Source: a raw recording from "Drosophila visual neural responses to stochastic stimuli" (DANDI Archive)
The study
The authors altered ion channel expression in single cell types of the fly motion-detection circuit, to ask how the timing of excitatory and inhibitory inputs relates to the speed tuning of the direction-selective T4 (light edges) and T5 (dark edges) neurons.

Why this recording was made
It is one of many, across manipulated flies and genetic controls, and was not chosen for what it shows. A living female fly, with RNAi against the calcium channel cacophony in the amacrine cell CT1, was imaged in the optic lobe by two-photon microscopy (930 nm). T4 and T5 express GCaMP6f, which brightens as calcium rises. Left: fluorescence, fixed contrast. Right: dF/F against each pixel's 25th percentile, black -28.9% to white +379.7%, dim pixels damped. The session included sine-wave gratings, but what was shown in this clip is not stored. Stripes or uniform flicker are probably stray stimulus light. The clip covers 0-59.69 s of a longer recording, four raw frames averaged per frame (about 0.31 s), assuming 13 Hz; the file's series header says 3 Hz, taken to be an error. Stored frames appear already motion-corrected, so black margins and jumps can occur. No scale; bleaching uncorrected; orientation uncertain.
Question for this movie: does T4/T5 fluorescence change during this minute, and if so where, when and how strongly, as distinct from movement or stray light?

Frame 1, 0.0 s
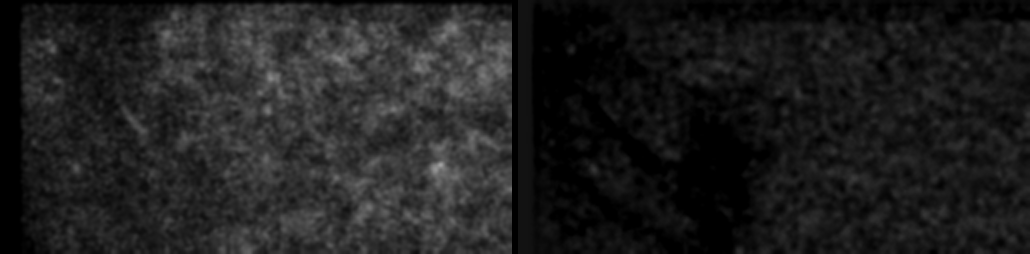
T4 and T5 are the fly's first direction-selective neurons, with columnar copies repeated across the visual field. T4 dendrites gather light-edge input in medulla layer 10 and T5 dendrites gather dark-edge input in lobula layer 1; both send axons to four lobula plate layers, one per preferred direction. Other work shows that selectivity comes from comparing excitation and inhibition that arrive from neighbouring points with different delays. CT1, one giant GABAergic amacrine cell per optic lobe, supplies part of that inhibition to both types through terminals in each column that act almost independently. Knocking down cacophony, the main presynaptic calcium channel, should alter CT1's calcium signals and GABA release, and so perhaps T4/T5 speed tuning.

At the start, the T4/T5 processes look quiet: GCaMP6f gives a dim, grainy glow across the densely packed neuropil, brighter on one side, with a thin streak that is probably a neurite or tract edge. Most of the neuropil sits near its 25th-percentile baseline, with no discrete active terminals. One patch and a narrow band read below baseline, darker than the empty margin, so they are dimmer now than for most of the minute; later activity or tissue displacement could explain that.

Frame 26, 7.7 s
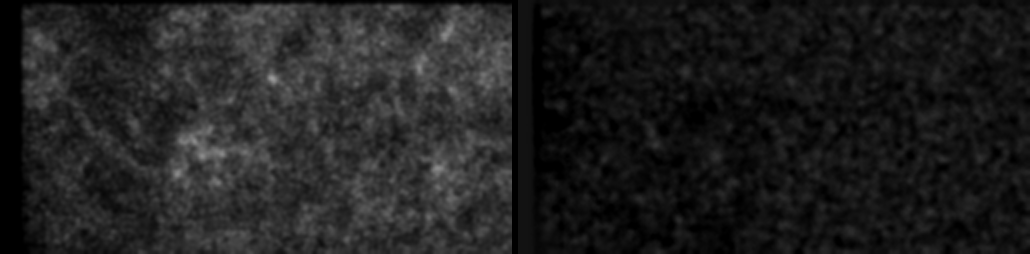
The T4/T5 neuropil shows no clear calcium response over these 7.7 s; what changes is most likely which part of it lies in focus. By 1.2 s a clump of labelled processes appears where the patch read below baseline, together with a long thin neurite or tract edge running alongside the first streak, which itself sits slightly displaced. The clump sharpens by 2.5 s and then persists to 7.7 s, while dF/F settles near baseline without rising above it.

A calcium rise confined to the clump would not readily explain a neurite appearing and a streak shifting in the same step, so the tissue probably moved, perhaps in depth, as the brain settled. This favours displacement over later activity for the dark patch and band in the first note, though a sustained calcium change in the clump cannot be excluded. Afterwards, the neuropil's small bright spots vary only about as much as the grain, so no T4/T5 terminals stand out as driven. That gives no measure of CT1's effect on them.

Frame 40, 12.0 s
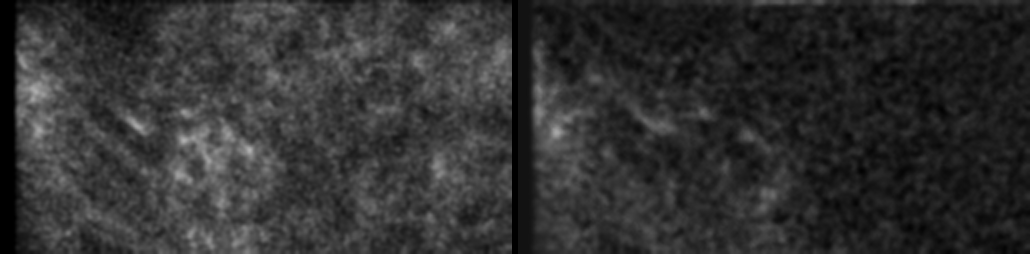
T4/T5 processes on the clump's outer side begin a calcium response, probably driven by something moving across the fly's view. GCaMP6f first rises faintly in the lower outer neuropil from about 9.8 s, by roughly a quarter of its resting level, after some 2 s of near-baseline signal. Between 11.7 and 12.0 s the rise becomes strong: about threefold at the brightest point of the outer neuropil and about double along the short neurite beside the clump, with weaker spots around it. The neuropil on the opposite side stays at baseline.

The neurites and the quiet neuropil keep their places through this step, so sideways movement does not explain the rise. A neurite brightening along its resting course together with the neuropil beside it is what synaptic drive to one retinotopic group of T4/T5 cells would produce. Stray light would not follow neurites or spare half the field.

The clump changes outline as parts of it brighten, so a small depth change could add to the picture. If a moving edge or bar is the cause, the active zone should move on through neighbouring columns.

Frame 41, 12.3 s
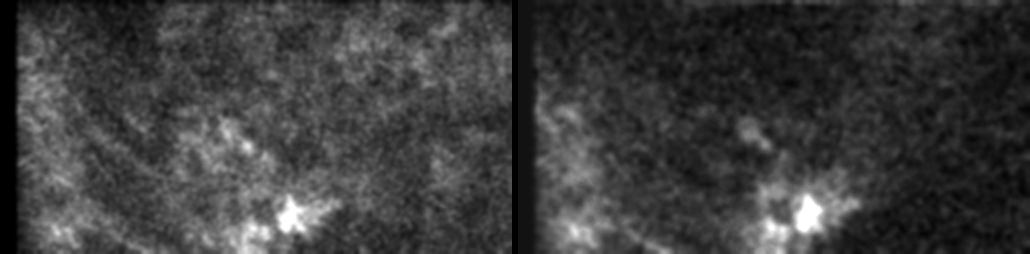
The T4/T5 response reaches a second group of processes beyond the clump. Within about 0.3 s a compact spot there exceeds the top of the dF/F scale (nearly fivefold), with weaker patches and branches around it, while the bright outer neuropil grows and its strongest part shifts along that neuropil. The short neurite that had lit up at 12.0 s begins to fade.

GCaMP6f can rise this fast, and the change is local: the quiet neuropil and the long neurite stay in register with their resting image, so there is no sign that the brain has shifted far enough to bring in a new structure this bright. A small depth change cannot be ruled out.

Two separate neuropils becoming active together fits T4/T5 cells seeing the same stimulus, whose dendrites and axon terminals lie in different places; which neuropil is which is a guess here. Other flies of this dataset, controls included, also brighten strongly within about a second or two of this point in their recordings, which points to the visual display and not to one fly's movement. The opposite side stays near baseline, so uniform stray light is unlikely.

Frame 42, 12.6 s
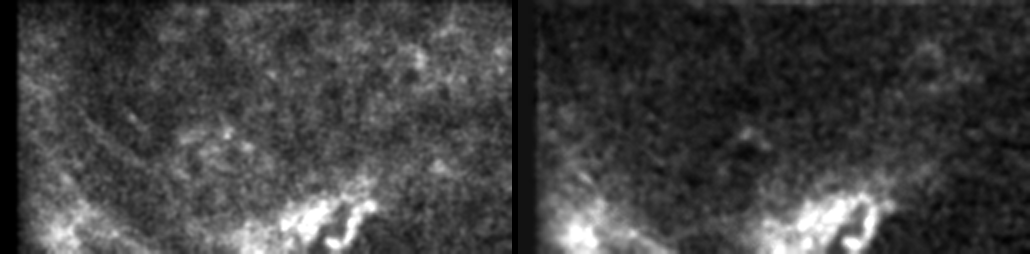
The T4/T5 response spreads along the neuropil boundary. Within 0.3 s the compact spot becomes a broad band of active processes, ending in a sharply outlined hook around a dark core, further from the clump than before. The hook could be a looping neurite or a group of terminals around an unlabelled profile.

In the outer neuropil the active zone has also moved on: its middle fades while the part nearest the lower edge becomes brighter than before, above the dF/F scale. Two retinotopic maps shifting their activity in the same step is what a stimulus travelling across the visual field would do to T4/T5 cells, neighbouring columns taking over in order.

Tissue movement explains this poorly, because the quiet neuropil keeps its place and detail and the resting neurites stay where they were. Small spots on the opposite side rise only weakly, so uniform stray light remains unlikely.

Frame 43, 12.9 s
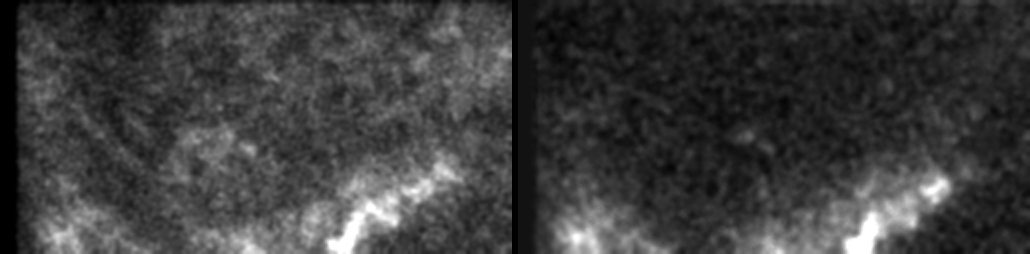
T4/T5 activity keeps passing from column to column along the neuropil boundary. Within 0.3 s the broad mass where the response began loses much of its signal, as GCaMP6f decay allows, and a narrow, jagged strip of active processes now runs on from the hook's place, away from the clump, through tissue that had been at baseline. One arm of the hook stays bright in nearly the same position, overlapping the new strip, so sites switch on before their neighbours have fully decayed.

Each site along the strip rises above half its peak for only about 0.6 to 0.9 s, a time that fits a brief calcium transient read by GCaMP6f. A sheet of tissue sliding through the plane could also give a moving bright zone, but it should disturb the rest of the field, and the quiet neuropil holds its place.

The outer neuropil fades but stays raised near the lower edge. The opposite side is back near baseline.

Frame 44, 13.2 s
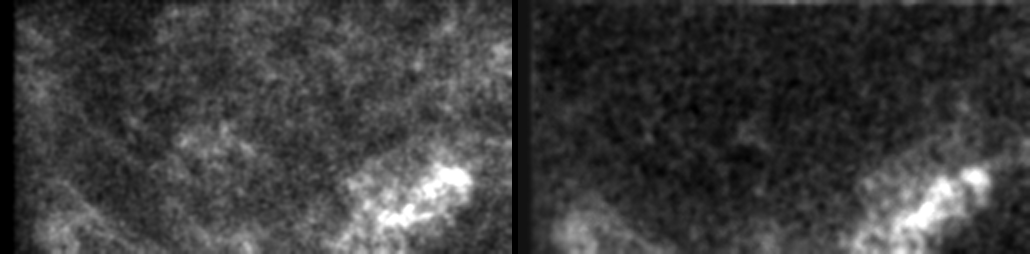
The wave of T4/T5 activity continues along the boundary, away from the clump. Within 0.3 s the arm of the hook loses most of its signal, the leading knob of the strip moves outward, and a thick, lobed mass brightens behind it, still above the dF/F scale. The strip is narrow across its width and long along its course, as expected for one layer of T4/T5 terminals; this is probably a lobula plate layer, where each layer holds the axons of cells preferring one direction.

The clump and the quiet neuropil hardly move, so the field did not slip, and activation of successive columns explains the travel better than an obliquely cut layer changing depth.

The outer neuropil keeps fading, leaving a rounded outline with thin neurites beside it. These are probably resting processes that show again as the diffuse signal around them drops. Most remaining neuropil stays near baseline, against uniform stray light.

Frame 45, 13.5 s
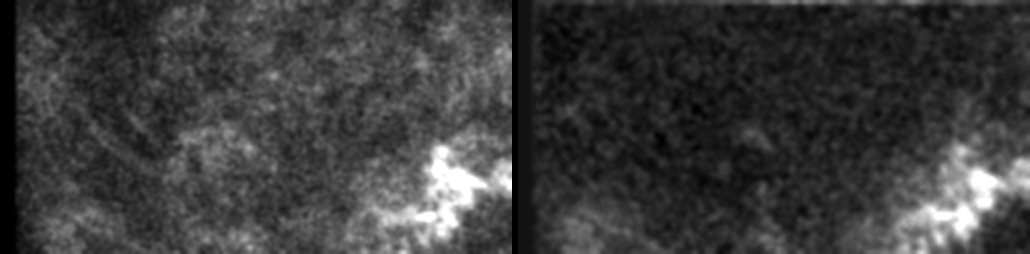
T4/T5 activity advances to the far edge of the field. In 0.3 s the lobed mass breaks into separate bright knots farther along the boundary, its trailing part fades to diffuse neuropil, and a new arm reaches the edge through tissue that was at baseline. The knots may be clusters of terminals belonging to neighbouring columns, switched on one after another.

The knots exceed the dF/F scale about 1.2 s after the first bright spot, but they are not the same processes: each place brightens and fades within about a second, and what persists is the travelling zone. That is the behaviour expected of retinotopic T4/T5 cells following a moving contrast, and not of bright resting label drifting through the plane.

Far from the wave, the two thin neurites beside the clump can be followed again where they lay at rest. Their contrast varies a little from moment to moment, so small focus changes may occur, but they do not travel with the bright zone.

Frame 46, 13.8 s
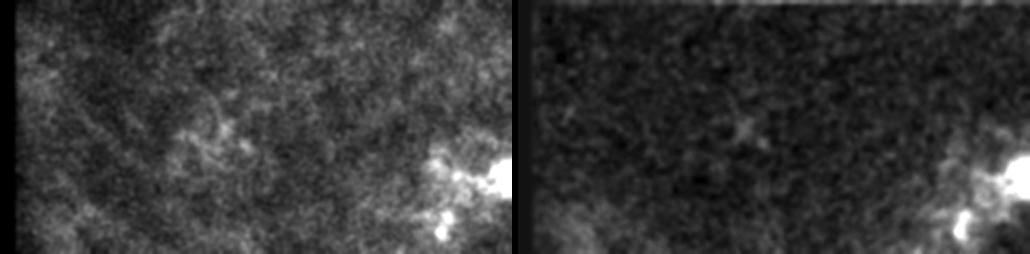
The wave of T4/T5 activity is leaving the field. Within 0.3 s the knots fade to faint, partly ring-like processes, while a broad, rounded mass rises above the dF/F scale at the field's edge, where the thin arm had just arrived. The mass may be a thick group of terminals, but the edge cuts it off. The bright zone has crossed from near the clump to this edge in about 1.4 s, at a fairly steady pace.

A compact spot nearer the boundary's other end stays bright in its own place while its neighbours fade. It is part of the wave, perhaps with a stronger or longer calcium load.

The clump looks slightly more branched and the neurites beside it less distinct, so a slight focus change may accompany the response. The rest of the neuropil stays near baseline and in register, against uniform stray light or a large movement.

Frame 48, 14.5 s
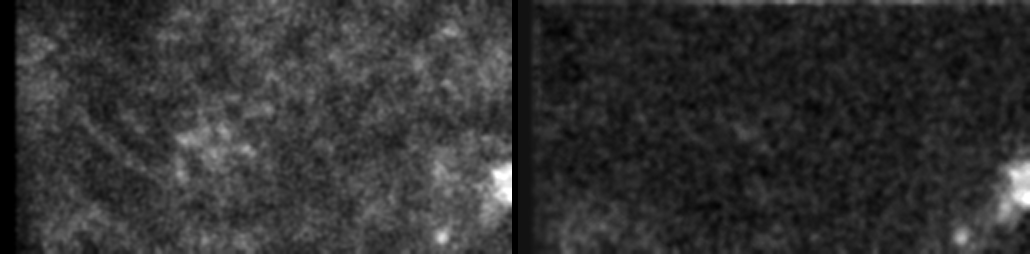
T4/T5 calcium is falling after the wave has passed, and GCaMP6f fades in place. By 14.2 s the processes between the compact spot and the mass at the field's edge have nearly returned to baseline, while the mass stays above the dF/F scale with a short tail along the boundary. By 14.5 s the mass has shrunk and mostly dropped back into range.

The compact spot shows the decay most clearly. It holds its place and fades in successive steps, from beyond the top of the scale at 13.8 s to about +240% at 14.5 s. A structure leaving focus could dim too, but the quiet neuropil and the resting neurites stay registered throughout, so ordinary calcium clearance and indicator unbinding are the simpler account.

The outer neuropil also declines slowly, keeping about half again its baseline signal. Elsewhere T4/T5 processes stay near baseline: the response was confined to the strip along the boundary and to the outer neuropil.

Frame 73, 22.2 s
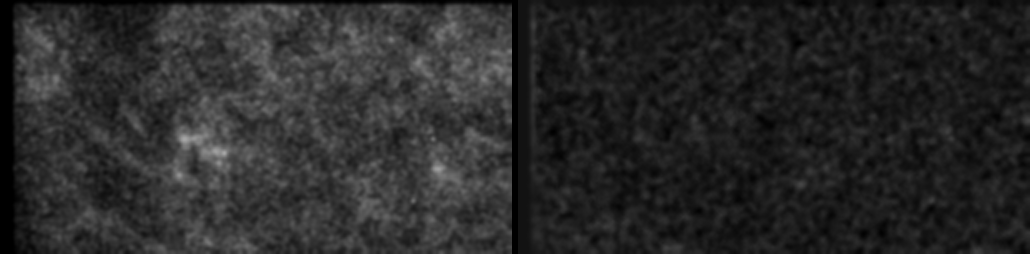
The T4/T5 processes return to rest. The compact spot, still in its place, falls below about +90% by 15.1 s, and the mass at the field's edge is down to a trace, closing a response of about 3 s. The outer neuropil keeps a weak raised signal, about 40 to 50% above baseline, to roughly 16 s before fading, perhaps slower calcium clearance there. No comparable response follows by 22.2 s.

The active sites leave little visible resting structure, as expected where resting GCaMP6f is dim: the processes become prominent only when calcium rises. The familiar clump and long neurites persist in their places, so the plane has not changed much.

A faint, short streak of raised dF/F along the clump's branches at 15.7 to 16.9 s is gone by 18.5 s. It is too weak to separate a small response from a slight focus shift. The quiet that follows shows that T4/T5 activity here is brief and episodic; alone it says nothing about CT1's inhibition.

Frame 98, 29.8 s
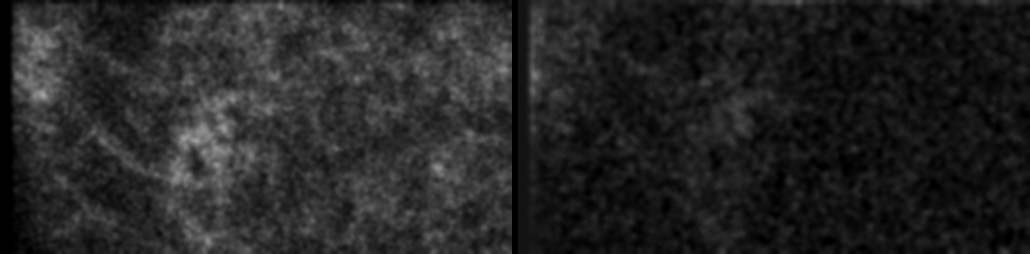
A second, much weaker T4/T5 response sweeps along the neuropil boundary, followed by a slow rise whose cause is less clear. The neuropil is quiet until 23.4 s. From about 24.3 s a patch of processes beyond the clump rises by roughly half its baseline, and by 25.8 s the raised patch has moved along the boundary toward the far edge and faded. This is the same course and direction as at 12 to 14 s, and other flies of the dataset, controls included, also brighten near 25 s, so a weaker visual drive is likely.

From 24.6 to 28.6 s the clump widens and extends into new branches, and the neuropil at the outer edge stays raised, at most about double its baseline near 26.8 s. Both weaken by 29.8 s. A sustained calcium rise could do this, but the lower outer neuropil dims over the same seconds and the neurites gain contrast, so a slow change of depth or tilt is at least as likely. The neuropil on the far side dips slightly, against stray light.

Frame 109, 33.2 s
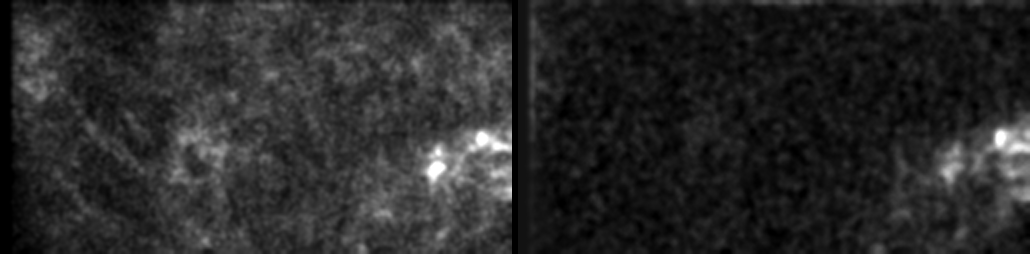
T4/T5 processes at the field's far edge start a strong calcium response. Until 32.6 s this neuropil stays at baseline, while the clump and the outer neuropil fade from their slow rise. At 32.9 s GCaMP6f brightens severalfold right at the far edge, and by 33.2 s a compact spot nearer the clump and looping processes between them are bright too, partly beyond the dF/F scale. The response therefore enters from the side where the 12 s wave had left.

The spot lies exactly on a small resting bright point visible since at least 29.8 s, and the clump, neurites and quiet neuropil keep their places. Activation of fixed terminals explains this well; the looping processes have no visible resting counterpart, but dim GCaMP6f at rest would account for that.

Other flies of the dataset, controls among them, also respond strongly within the next two seconds of their recordings, so a shared visual stimulus is the likely drive. The local pattern argues against uniform stray light.

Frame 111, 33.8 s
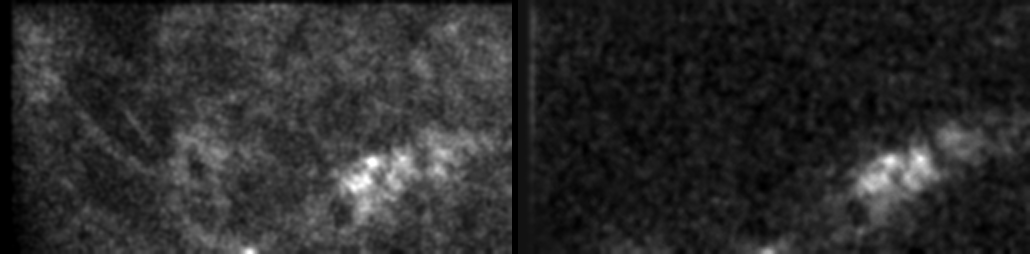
T4/T5 activity travels along the boundary toward the clump, opposite to its course at 12 to 14 s. The looping processes at the far edge lose their brightness by 33.5 s, the compact spot stays bright in place at 33.5 s and has fallen to a diffuse, dimmer patch by 33.8 s, and a broad mass on its clump side brightens into knots beside a dark core.

The spot's rise and fall in one place, above half its peak for about 0.6 s, is a transient of fixed processes. Its neighbours follow in order, so the bright zone moves because successive columns switch on, as T4/T5 cells would when a contrast crosses the visual field in the opposite direction.

The active strip now runs parallel to the earlier one but closer to the quiet neuropil. In other work, lobula plate layers are arranged so that adjacent ones carry opposite directions [PMC7069908], so these may be two neighbouring layers.

The short neurite beside the clump looks a little sharper, perhaps a slight focus change, but the quiet neuropil does not move.

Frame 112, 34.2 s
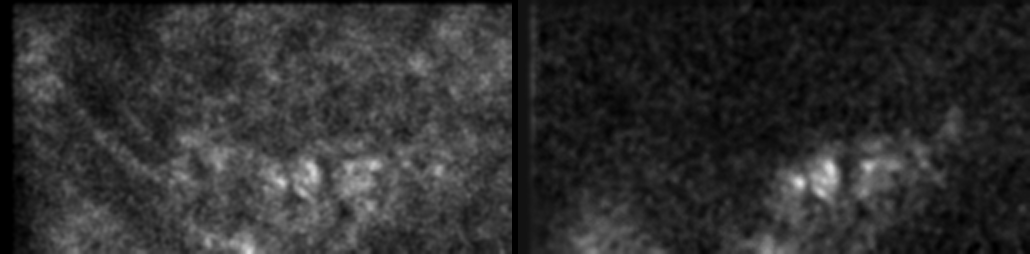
The T4/T5 wave moves further toward the clump. Within 0.3 s the brightest knots of 33.8 s fade, and a compact knot and a lobed, partly ring-like process light up nearer the clump, where dF/F had been near baseline, with a dimmer group decaying behind them across a dark cleft. The knots probably mark clusters of terminals in neighbouring columns, seen one after another as calcium rises and falls.

A compact spot at the field's lower edge keeps its place and broadens, another fixed group of active processes, though the edge cuts it off. The outer neuropil now begins to rise too, first near its lower end. At 12 s that neuropil had been active from its upper part downward, so starting from below suggests its sequence may be reversed as well.

The short neurite is less distinct while the long one remains, and the clump's lower outline weakens; small focus changes may contribute. The quiet neuropil keeps its place near baseline, against uniform stray light and large movement.

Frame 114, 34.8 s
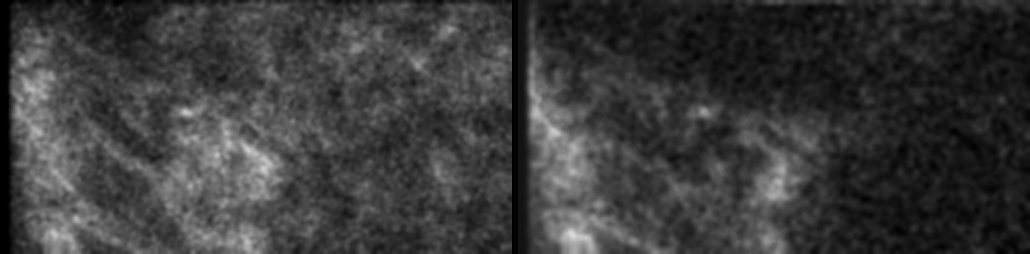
The T4/T5 wave reaches the clump while the outer neuropil becomes strongly active. By 34.5 s the knots lie close to the clump and the group behind the cleft has largely decayed; by 34.8 s they fade into a broader, diffuse brightness, with a small spot above it. In the outer neuropil GCaMP6f is brightest near the lower edge at 34.5 s and raised along most of that side by 34.8 s, so its activity is climbing, the reverse of its order at 12 s.

The long neurite brightens along its resting course at 34.5 s, and fine neurites show within the outer neuropil at 34.8 s. Calcium filling fixed, normally dim processes would reveal them this way, and such neurites could be T4/T5 axons or branches linking the two neuropils, though nothing here traces them.

The black margin narrows only slightly, which makes dF/F right at the border unreliable but fits no large displacement. A small depth change may add to the clump's altered outline. The opposite side is back near baseline, against uniform stray light.

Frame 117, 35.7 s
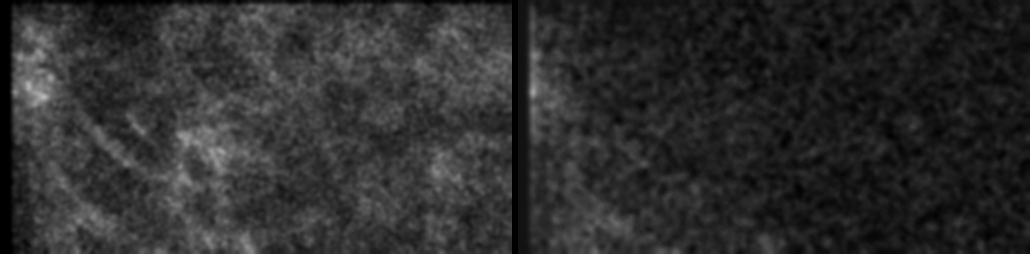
The second strong T4/T5 response ends, about 2.8 s after it entered from the far side. By 35.1 s the clump loses most of its raised signal and shows its small ring-like knots again, while activity in the outer neuropil has reached its upper part and fades there over the next two steps. At the same moment the short neurite and thin processes above the clump light up on their own courses. The short neurite also lit at 12.0 s, again when the upper outer neuropil was active, so these neurites seem to belong to the same part of the map, a sign of activity in fixed cells more than of a changing plane.

The wave thus crossed both neuropils in the opposite order from 12 to 14 s, at a similar pace of about 1.4 s across the strip. Opposite stimulus directions activating different T4/T5 subtypes would explain this; opposite tilts of the brain would not light the same neurites at matching points of the sequence. By 35.7 s the familiar neurites and a smaller clump remain near baseline, with weak residual signal on the outer side. The opposite side stays at baseline.

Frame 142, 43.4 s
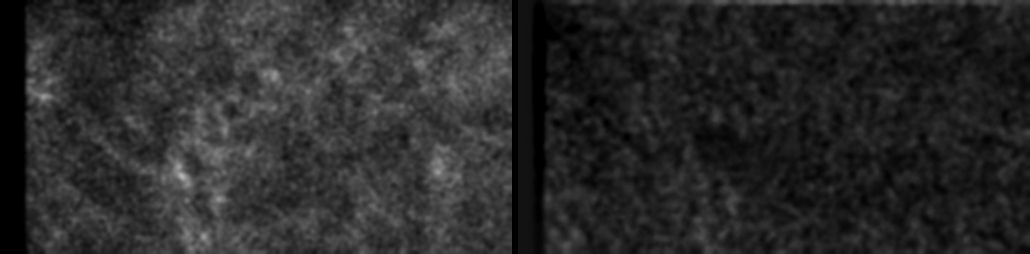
The T4/T5 neuropil goes quiet again, and near the end the brain itself moves. The residual signal on the clump's outer side fades from 35.7 s, leaving only a weak trace along the lower edge by 38.2 s. Through 42.2 s the two parallel neurites and the ring-shaped clump keep their places near baseline, with no new calcium response. Activity in these cells therefore comes in brief episodes separated by seconds of rest.

By 43.4 s the black margin has about doubled in width, the clump breaks into small knots extending up and down from it, the long neurite loses contrast and the short one blurs: a real displacement, probably with a change of depth. dF/F dips slightly where part of the ring had been and rises only faintly below it, as expected when one set of processes replaces another in the plane.

This gives a useful comparison. Here the tissue clearly moves and no bright zone appears, while the strong responses at 12 and 33 s came with little displacement. The compact resting spot on the opposite side shows no clear rise.

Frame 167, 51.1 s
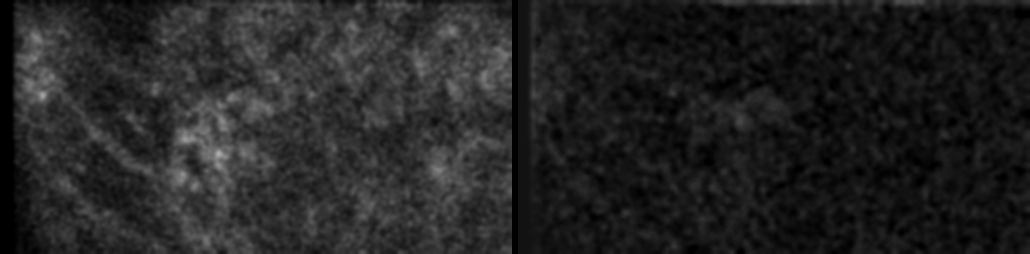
A third, small T4/T5 response appears at the far side, on the course of the 33 s wave. From 45.2 s GCaMP6f rises in the compact resting spot and peaks there at 45.5 s, nearly fourfold; a short arched process beside it peaks at 45.8 s, about threefold. By 46.2 to 46.5 s both have nearly faded and a weak patch, raised by less than half, appears further along toward the clump. All is back at baseline by about 46.8 s.

The spot was also active at 33.2 s, so the same fixed processes respond again, and the activity again drifts toward the clump. Other flies of the dataset, controls included, respond near 46 s with the same drift, so a weaker or less well-placed stimulus in that direction is likely.

The brain is still recovering from its shift, with the long neurite sharpening by 45.8 s and staying sharp after the bright signal has gone, so movement does not explain it. The confined signal argues against stray light, and nothing here shows an effect of CT1.

From 48.6 s the clump rises weakly, and at 49.8 s so does the long neurite, probably through small focus changes.

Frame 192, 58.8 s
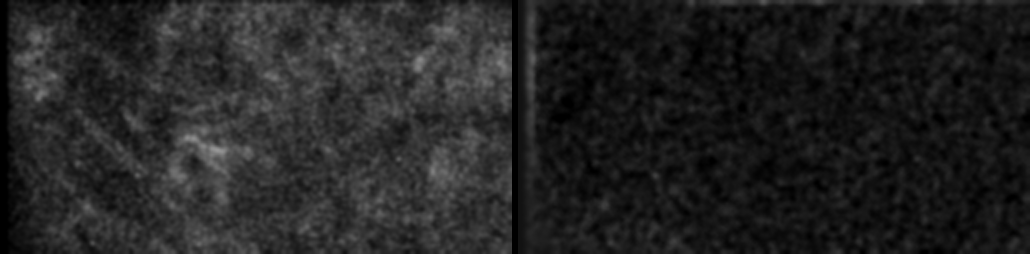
The T4/T5 neuropil stays quiet through 57.5 s. The weak rise beside the clump at 51.1 s is almost gone by 52.3 s, and dF/F then stays near baseline with only grain-level flicker. The ring-shaped clump and parallel neurites keep their places, so the plane still holds labelled processes that could have reported a calcium rise. The compact spot also persists without brightening. By 58.8 s the clump's upper rim sharpens into a thin branch while the long neurite and the spot lose some definition, probably a slight focus shift, and only a trace of raised signal shows in the lower outer neuropil.

The quiet gives the episodes their meaning. Strong activity at about 12 to 15 s and 33 to 36 s, and weaker activity near 25 and 46 s, stand out as brief, ordered responses of T4/T5 cells on a still background. They recur at roughly the same times in other flies of the dataset, with and without the knockdown, so they probably follow the visual stimulus. Without the stimulus record, and with one clip per fly, they cannot show what losing cacophony in CT1 does to speed tuning.

